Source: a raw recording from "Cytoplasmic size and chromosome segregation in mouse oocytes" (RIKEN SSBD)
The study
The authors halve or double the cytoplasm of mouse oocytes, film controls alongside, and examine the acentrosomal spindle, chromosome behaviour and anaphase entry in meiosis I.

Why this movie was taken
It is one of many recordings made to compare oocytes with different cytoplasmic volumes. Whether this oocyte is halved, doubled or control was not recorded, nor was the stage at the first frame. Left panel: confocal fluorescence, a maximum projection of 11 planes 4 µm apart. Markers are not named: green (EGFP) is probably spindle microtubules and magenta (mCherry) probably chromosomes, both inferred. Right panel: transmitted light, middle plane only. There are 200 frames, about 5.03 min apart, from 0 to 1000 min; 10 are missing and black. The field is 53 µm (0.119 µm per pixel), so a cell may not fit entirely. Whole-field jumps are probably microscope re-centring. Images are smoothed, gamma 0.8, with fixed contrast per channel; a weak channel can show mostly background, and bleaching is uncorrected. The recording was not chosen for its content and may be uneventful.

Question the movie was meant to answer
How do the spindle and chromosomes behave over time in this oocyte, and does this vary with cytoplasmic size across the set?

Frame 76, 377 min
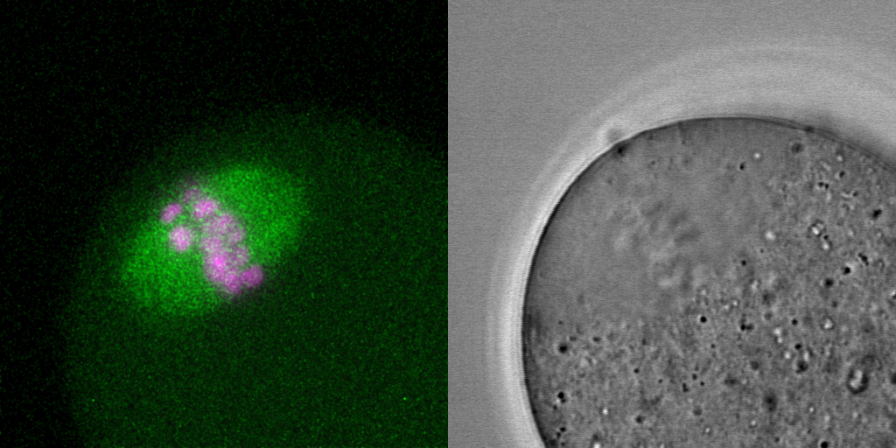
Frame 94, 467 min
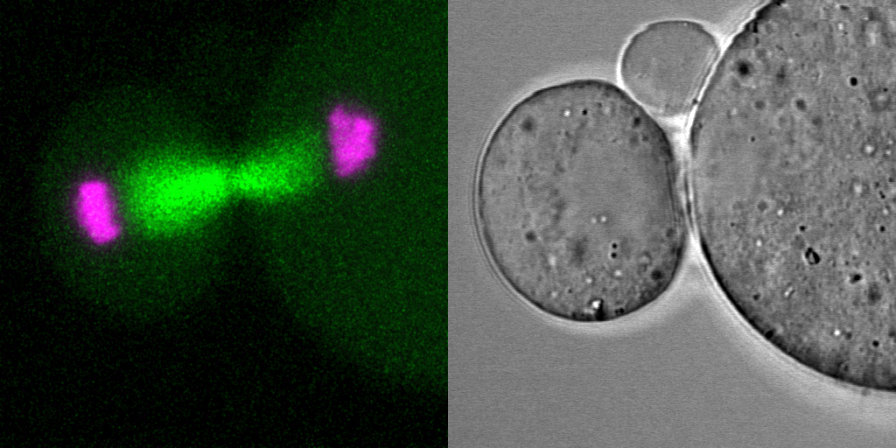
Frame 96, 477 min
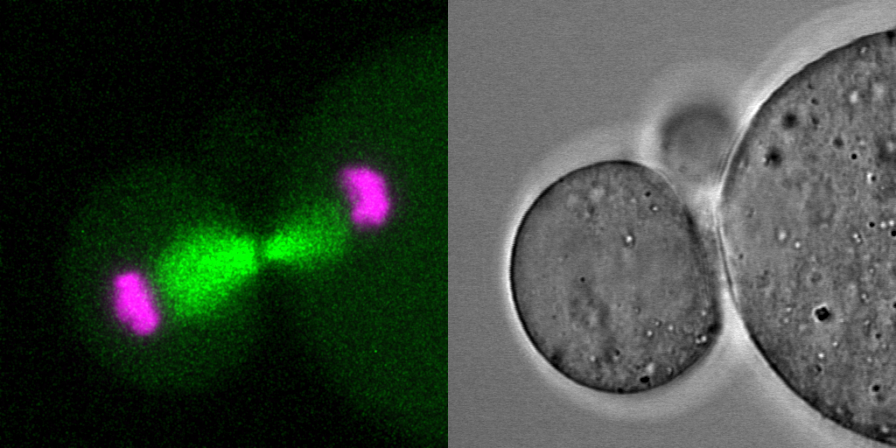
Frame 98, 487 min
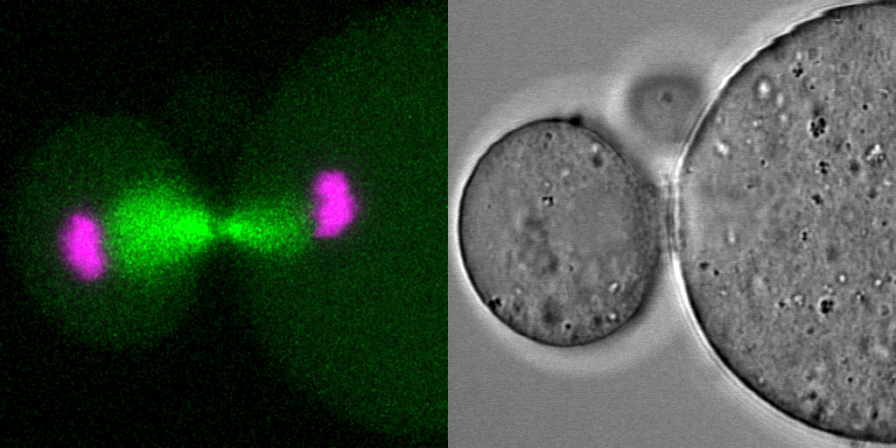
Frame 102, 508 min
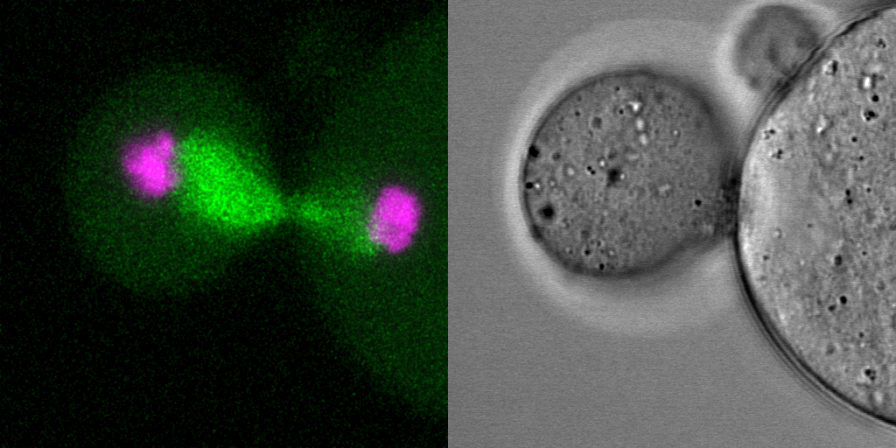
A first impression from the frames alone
A spindle parallel to the cortex raises two bulges at anaphase I; one becomes the polar body and the other may be left as an anucleate third body. Seen: homologues separate while the spindle is still parallel to the cortex, and two smooth bulges are present at 442 min. By 457 min the spindle has swung, so that one set is in a polar body of about 28 µm. A body of about 12 µm without detectable chromosomes then sits in the cleft. Established: chromatin near the mouse oocyte cortex can induce local actomyosin and protrusion, and late spindle rotation is typical of meiosis II more than meiosis I. Inference: each chromosome set may have raised its own bulge, one won by spindle rotation, and the loser was pinched off and not reabsorbed. Frames 90-91, which would show the transition, are missing, so the origin of the third body is not proven.

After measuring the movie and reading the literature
Extra small bodies beside dividing mouse eggs
In three of three filmed first divisions of manipulated-series mouse eggs, bulges rose near the dividing chromosomes and one or more small extra bodies were later seen beside the polar body, but how the bodies formed was not seen directly.

No bulge was followed without a gap into a small body (0 of 3), bulges and chromosomes could not be matched in depth, and no membrane, actin or myosin marker was imaged. The origin of the bodies therefore remains an inference.

When a mouse oocyte divides in meiosis I it normally pushes out one polar body. Here the surface does something less tidy. At 437 min the cortex is smooth in the imaged plane; five minutes later, as homologues part, two bulges of about 14.5 and 12 µm stand on it. The spindle had lain 13-21 degrees from the cortical tangent. Three frames on, with two missing, its axis is perpendicular and one chromosome set is in a polar body. An 11-12 µm body with faint cytoplasmic green and no detectable chromosomes remains beside it. The observation stands.

The first reader proposed that each chromosome set raised its own bulge and that the loser was shed. In the main movie one bulge lies near the midzone (-0.23) and one over the right set (+0.97); none is seen over the left set. But the second bulge lies near a set in 3 of 3 anaphases, and in the main movie that one matches the third body in size, both of which favour the first reader.

In L15 two lobes cover the two sets; smaller 7-9 µm blebs then arise in and beside the cleft, and two bodies lie there later. In L32 a 9 µm bleb near the projected midzone is followed, across one missing frame, by a small body at the polar-body base for about an hour. Bulges and small bodies thus occur in 3 of 3 anaphases; L1 never reaches anaphase. Absence of chromosomes and spindle angle were measured in only 1 of 3.

I favour blebs left outside the furrow (about 50%) over a shed losing protrusion (about 20%) or blebbing mainly from manipulation (about 20%). The bodies are seen in single transmitted planes, and the main one also in fluorescence, so projection did not create them. Projection of chromosomes against one transmitted plane could, however, create the apparent bulge positions, and a plane could hide a bulge. Texture did not separate clear blebs from lobes.

In meiosis II, paired protrusions form and the loser collapses. A meiosis I study reports a protrusion starting after anaphase onset. What is left is persistent small bodies in three recordings of one manipulated set, with no untouched control. I found none in print, but searches were limited and the source paper was readable only as its abstract.

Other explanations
1. Each chromosome set raises its own protrusion, one becomes the polar body and the loser is pinched off (first reader), about 20%. For: one lobe over each set in 1 of 3 (L15 frame 78: -1.06, +1.14); one bulge near a set in 3 of 3; 12 µm bulge and 11.5 µm body alike in the main movie. Against: no bulge over the left set there; in L15 the small blebs are additional to the lobes; in published MII the loser retracts. 2. Manipulation, zona removal, injection or light makes the cortex blebby and is the main cause, about 20%. For: no zona is visible and the set is micromanipulated; no untouched comparison exists. Against: bulges begin within one 5 min frame of segregation in the main movie and L32 (within three frames in L15, two missing), with none in the earlier frames sampled. It could also act together with the best explanation. 3. Unrelated debris or a neighbour's polar body, about 7%: parts of each surface were out of field, and L32 has neighbours; but the bodies recur beside the division site in 3 of 3. 4. One protrusion cut twice or an optical artefact, about 3% for the third body, seen in focus and in fluorescence; higher for the two overlapping bulge outlines.

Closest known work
Nearest: PMC8448345 (opened, passages): anaphase II makes two protrusions, one above each DNA cluster, with a furrow facing the central spindle; rotation puts one cluster in the polar body and the other protrusion collapses. Same: paired bulges and change to a perpendicular spindle. Differs: MII, the loser retracts, no third body in the passages read. PMC6168559 (opened): MI protrusion begins only after anaphase onset (20 of 20) and envelops the leading pole; it cites an older claim of a parallel MI spindle that rotates. Differs: a single protrusion, no leftover bodies in the passages read. PMC3690527 (opened, passages): Cdc42-GTP cap over segregated homologues in MI, two protrusions in MII. PMC3179692 (opened, passages): cap protrusion and unilateral midzone furrow in MII. PMC3135614 (opened, passages): mouse oocyte blebs with cytoplasmic content, under simulated microgravity and around the oocyte. PMC7341875 (opened, passages): MI protrusion and furrow geometry. Left as new: only the small persistent bodies beside the MI division site, in 3 of 3 recordings of one manipulated set.

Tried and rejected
Texture as a sign of a hyaline bleb failed: main bulges are clearer than cytoplasm (7.6 against 11.2-15.7), but the subcortex was already so at frame 88 (4.6-6.0); L15 small blebs are not clearer (11.7, 13.9 against 11.8-18.3), the L15 large lobes are (6.1, 7.5 against 13.4-14.2), and the L32 bulge is within range (9.9 against 9.1-14.7). So lobes and blebs are told apart here by size and place only. Angles from chromosome clusters at frames 87-88 and an oocyte circle fitted to too few points at frame 89 (28.8 µm, 58 degrees) were unreliable. The first green-plus-red spindle mask caught the chromosome plate; green alone was used. Bulge ellipses and bleb centres are by hand. Dark out-of-focus bodies at frames 132-160 could not be linked to the third body. Cytoplasmic size could not be tested: treatment unknown, cells cut by the field.

